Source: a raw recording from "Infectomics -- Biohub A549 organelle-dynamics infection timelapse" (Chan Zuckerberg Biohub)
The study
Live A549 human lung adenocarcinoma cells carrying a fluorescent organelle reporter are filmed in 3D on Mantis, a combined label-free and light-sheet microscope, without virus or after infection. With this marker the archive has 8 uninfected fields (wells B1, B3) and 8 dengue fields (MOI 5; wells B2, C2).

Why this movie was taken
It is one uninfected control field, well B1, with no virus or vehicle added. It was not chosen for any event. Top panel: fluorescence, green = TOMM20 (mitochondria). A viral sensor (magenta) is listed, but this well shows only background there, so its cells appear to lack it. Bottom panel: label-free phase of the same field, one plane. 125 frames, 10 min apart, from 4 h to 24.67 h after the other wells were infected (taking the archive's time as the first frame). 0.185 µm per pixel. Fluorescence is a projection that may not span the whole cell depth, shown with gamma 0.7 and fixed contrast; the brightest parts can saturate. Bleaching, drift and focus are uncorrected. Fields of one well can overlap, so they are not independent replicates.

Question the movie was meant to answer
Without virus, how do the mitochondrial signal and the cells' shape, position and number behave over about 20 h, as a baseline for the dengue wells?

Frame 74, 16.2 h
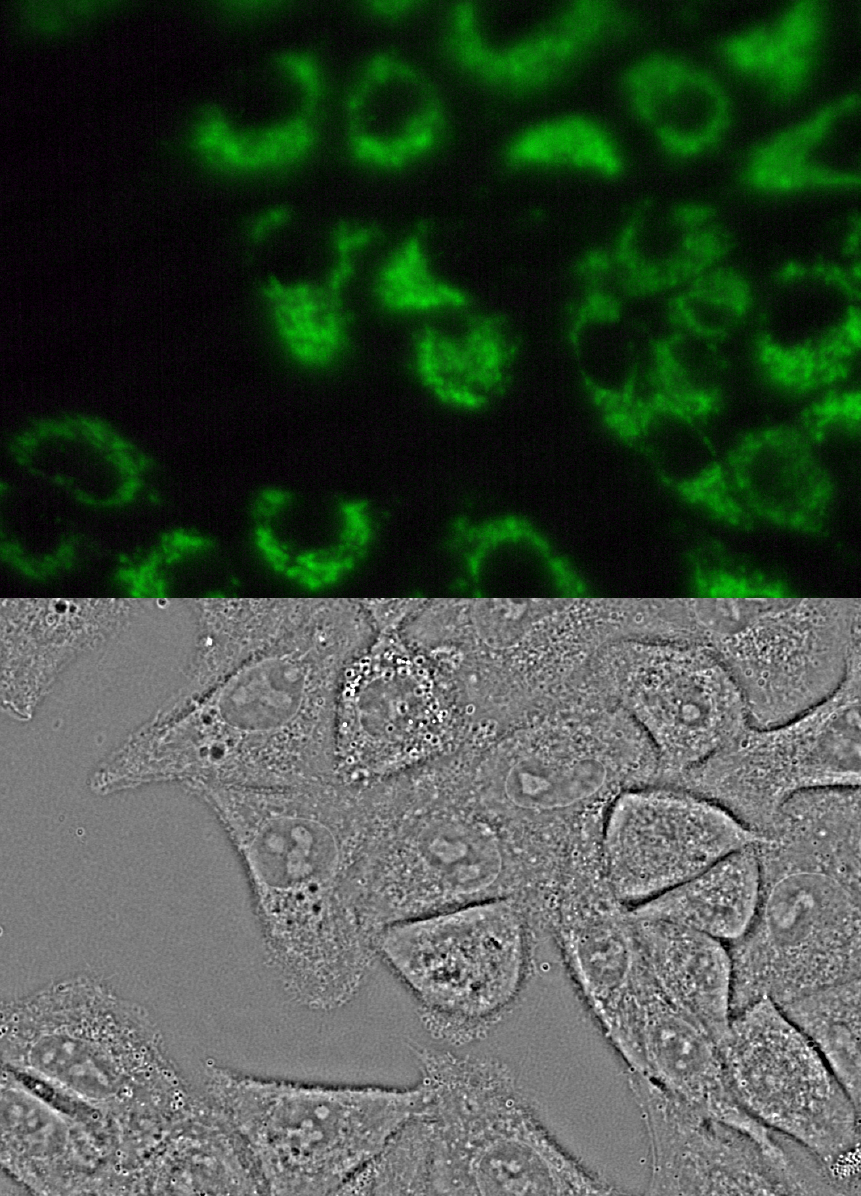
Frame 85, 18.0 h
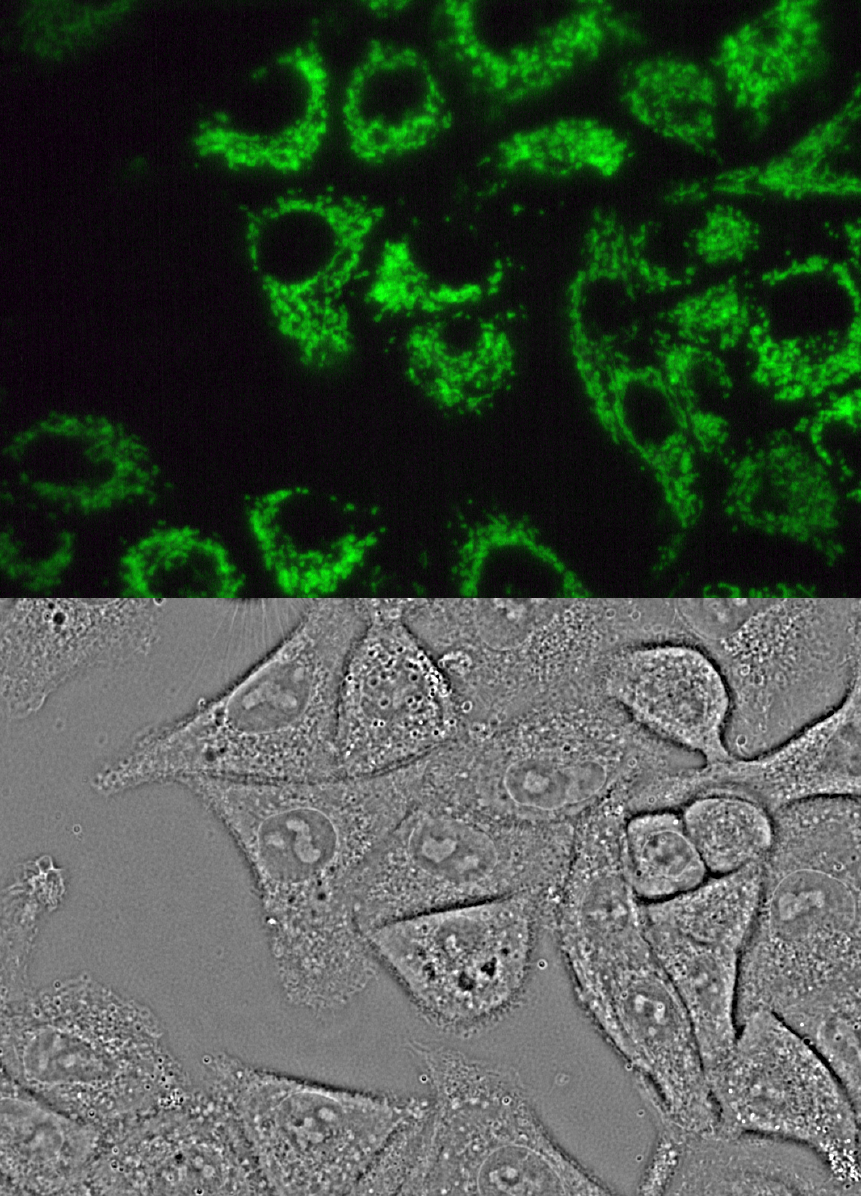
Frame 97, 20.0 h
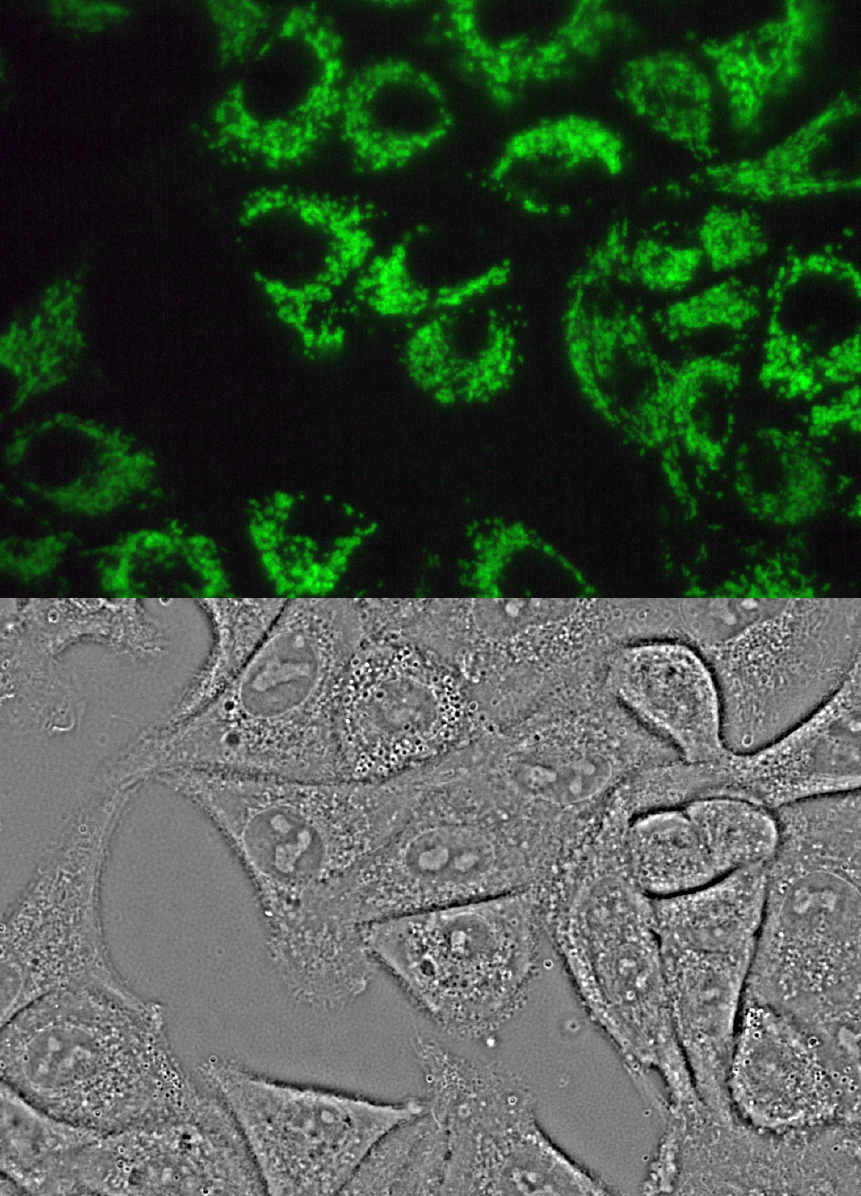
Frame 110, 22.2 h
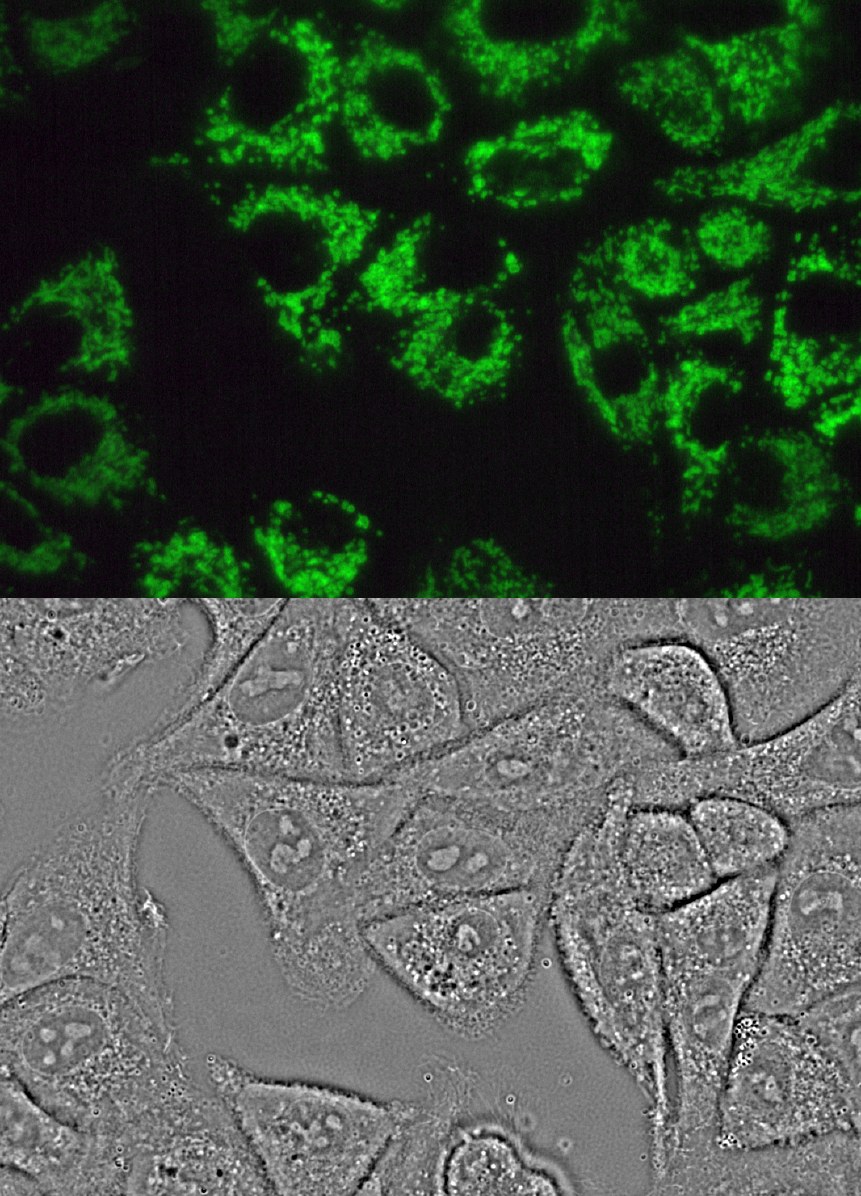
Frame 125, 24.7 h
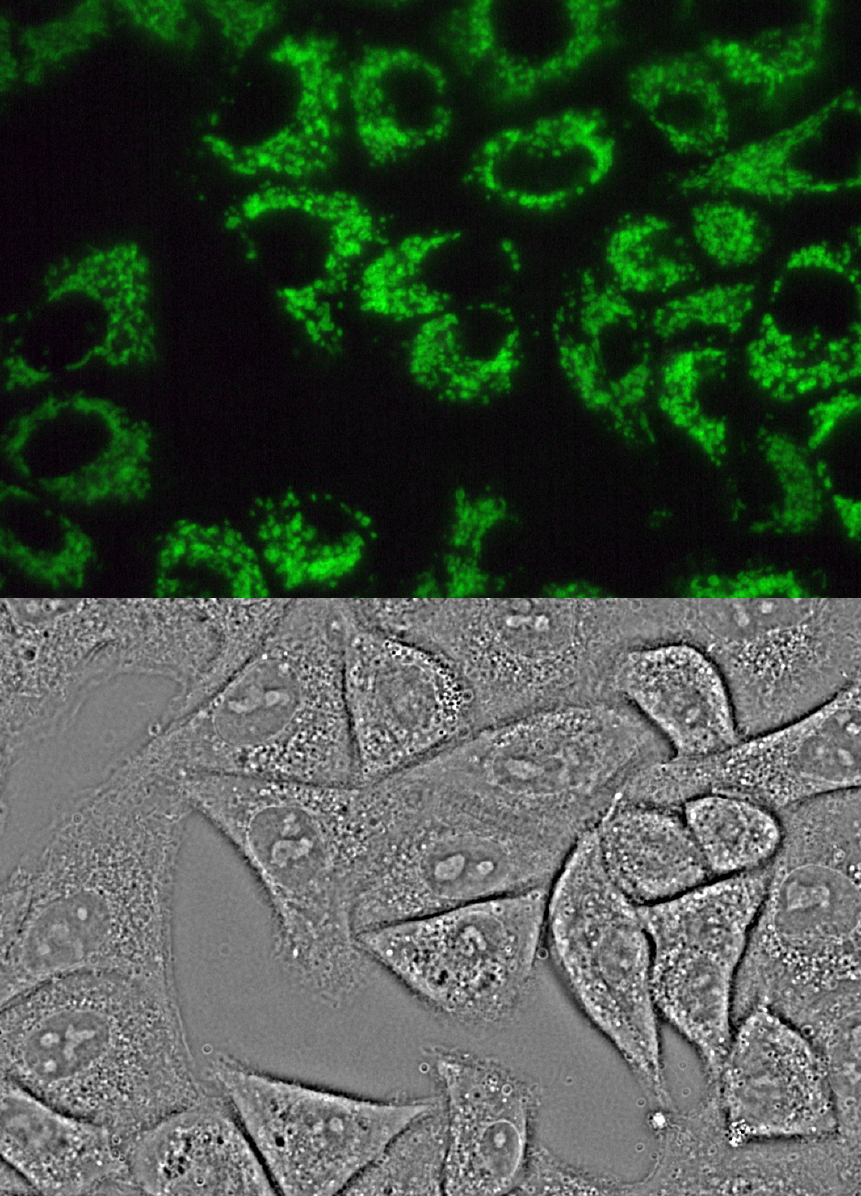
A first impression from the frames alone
A mitochondrial arm extends, beads, and leaves a swollen outpost cut off from the cap. Frames: an arm reaches from the one-sided cap along the nuclear edge by 17.5 to 20 h. By 20.5 to 21.0 h its stem thins into dots while its tip gathers into a bright knot. The knot is nearly isolated at 21.7 to 22.8 h, shrinks to one or two bright pieces by 23.3 to 24.0 h, and only small dots remain at 24.7 h. The notes mention only that this daughter stays one-sided. Inference: ring closure was started and then failed here, while the sister completed its ring. The fading knot could reflect local fission, return transport, movement out of the imaged depth, or mitophagy.

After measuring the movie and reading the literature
A mitochondrial island persists across the nucleus
In an uninfected lung cancer cell, a string of mitochondria grew along the nucleus from the main pile, lost its middle, and left a small cluster on the far side that dimmed unevenly but was still there about two to three hours later; its sister and one cell in another well did something similar.

What cannot be tested comes first. These are projected images every 10 min with no marker of microtubules, fission or mitophagy, so the cause of the break is unknown. The one check of transport that could be made did not support simple return to the main pile: the stem lost 309 units, the tip gained 76, and the cap lost signal too; the cell's total fell 19%.

What is seen is solid for this cell. Its mitochondria sit as a cap left of the nucleus. With the nucleus followed by its nucleoli and fluorescence unrolled around it, an arm grows along the lower edge and reaches the right pole by about 18-19 h. Its middle then empties: stem signal falls from 6.4 at frames 95-99 to 0.8 at 110-114, and cap-to-knot connection from 0.25 to 0.016, while the knot remains bright. Individual frames show beads, then a gap. The knot belongs to this cell and not the neighbour. It does not fade smoothly: about 36, then 95, then 67, with beads left at the end. A link at depths outside the projection cannot be excluded.

The behaviour recurs in few cells. Three cells in two of five movies show an arm or ring breaking to leave a far-side island; two are sisters, so there are two lineages. One of four other movies gave clear cases, in an uninfected well, so dengue is not required. Many capped cells lack an island, and rates were not measured.

'Failed ring closure' goes beyond the evidence. In the sister, a ring just after division opened within about 30 min, left an island detected through frame 69, and the ring nearly closed many hours later. That is one cell, and whether the island joined the later ring is not shown.

The lower neighbour's border approached as the stem emptied, but this association vanished or reversed on detrending, and the B3 cell had ample room. Loss from the imaged depth remains a serious rival. Late swelling of mitochondria may reflect imaging stress.

The nearest opened paper, PMC4538849, shows mitochondrial redistribution after division; PMC8301041 shows that mitochondria are often separate and microtubule-positioned. What remains new is a small descriptive case. The record has no paper and does not report it. The useful test is 3D imaging every 30 s with microtubules labelled and the island photoactivated.

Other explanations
1) Movement out of the imaged depth, or incomplete projection: about 25% as main cause of the gap. For: 19% of the cell's summed signal is unaccounted for, and the knot dips and recovers. Against: cap sharpness and field brightness stay flat; the stem clears in order over about 2 h.
2) Squeezing by the lower neighbour: 10%. Nuclear edge to border fell from about 4.1 to 2.4-2.7 µm; raw rank correlation with connection 0.72. Against: -0.52 after linear detrending, -0.20 (p=0.26) after quadratic; the B3 daughter lost its arm with wide cytoplasm beside the nucleus.
3) Fission of one continuous tubule: 8%. Against: chain of separate rings and dots long before the gap. Not testable at 10 min.
4) Mitophagy: under 5%. Against: knot rebounds and beads persist; no reporter. It is not excluded for the lost stem.
5) Overlapping neighbour: about 2%; phase overlay places the knot in this cell.
6) Light stress or long filming as a contributor: 30-40% (overlaps with the others). Mitochondria become larger and ring-like late; no unilluminated control. Against as sole cause: B3 island at frames 3-40.

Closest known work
Nearest: PMC4538849 (Miro/Cenp-F; passages opened). Same: after division mitochondria in human cells are redistributed, moving outward from the division plane; without Miro they stay clumped round the nucleus. Differs: no arm along the nucleus leaving a far-side island in the passages read.
PMC8301041 (Tom20 gradients; passages opened). Same: mitochondria of cultured cells are often physically separate, positioned with microtubules and re-sorted soon after division. Differs: perinuclear-to-peripheral gradients, not an island.
PMC12162348 (Galectin-8; abstract only): fragmentation, perinuclear relocation, donut shapes in MDCK/RPTEC cells; an induced response.
PMC11853634 (pearl-necklace phototoxicity; abstract only): linked constricted and swollen regions in fibroblasts.
Left as new: only the description of a far-side island lasting hours in a few A549 cells. Ten searches, none found it; that is weak evidence of absence.

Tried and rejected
Neighbour overlap: rejected by phase overlay. Squeezing as a clear cause: did not survive detrending; frames with poor border fits (e.g. 109, 111-113) were left out of the detrended test. First gap-against-stem test over all frames (rho 0.29) was confounded because the arm did not yet exist. Steady fading: contradicted. Return of the stem to the cap: not supported by the budget, and the near-nucleus cap signal also fell, 8.8 at frames 95-99 to 4.6 at 120-124. Far-side preference and rate per cell: not tested; no careful count of all capped cells was made. The sister's flank signal rose to 3.12/2.36 at frames 116-123 but was 1.93/2.01 at 124-125, so closure is not perfectly steady.
Could processing have made it? Projection could hide a deep link between cap and knot or produce the knot's dips; it could not easily create the ordered frame-by-frame emptying in three cells. No temporal averaging was applied by me; group means are over 4-6 frames and individual frames show the gap. Gamma was inverted before measuring. Defocused frames 44 and 74 lie outside the target event.

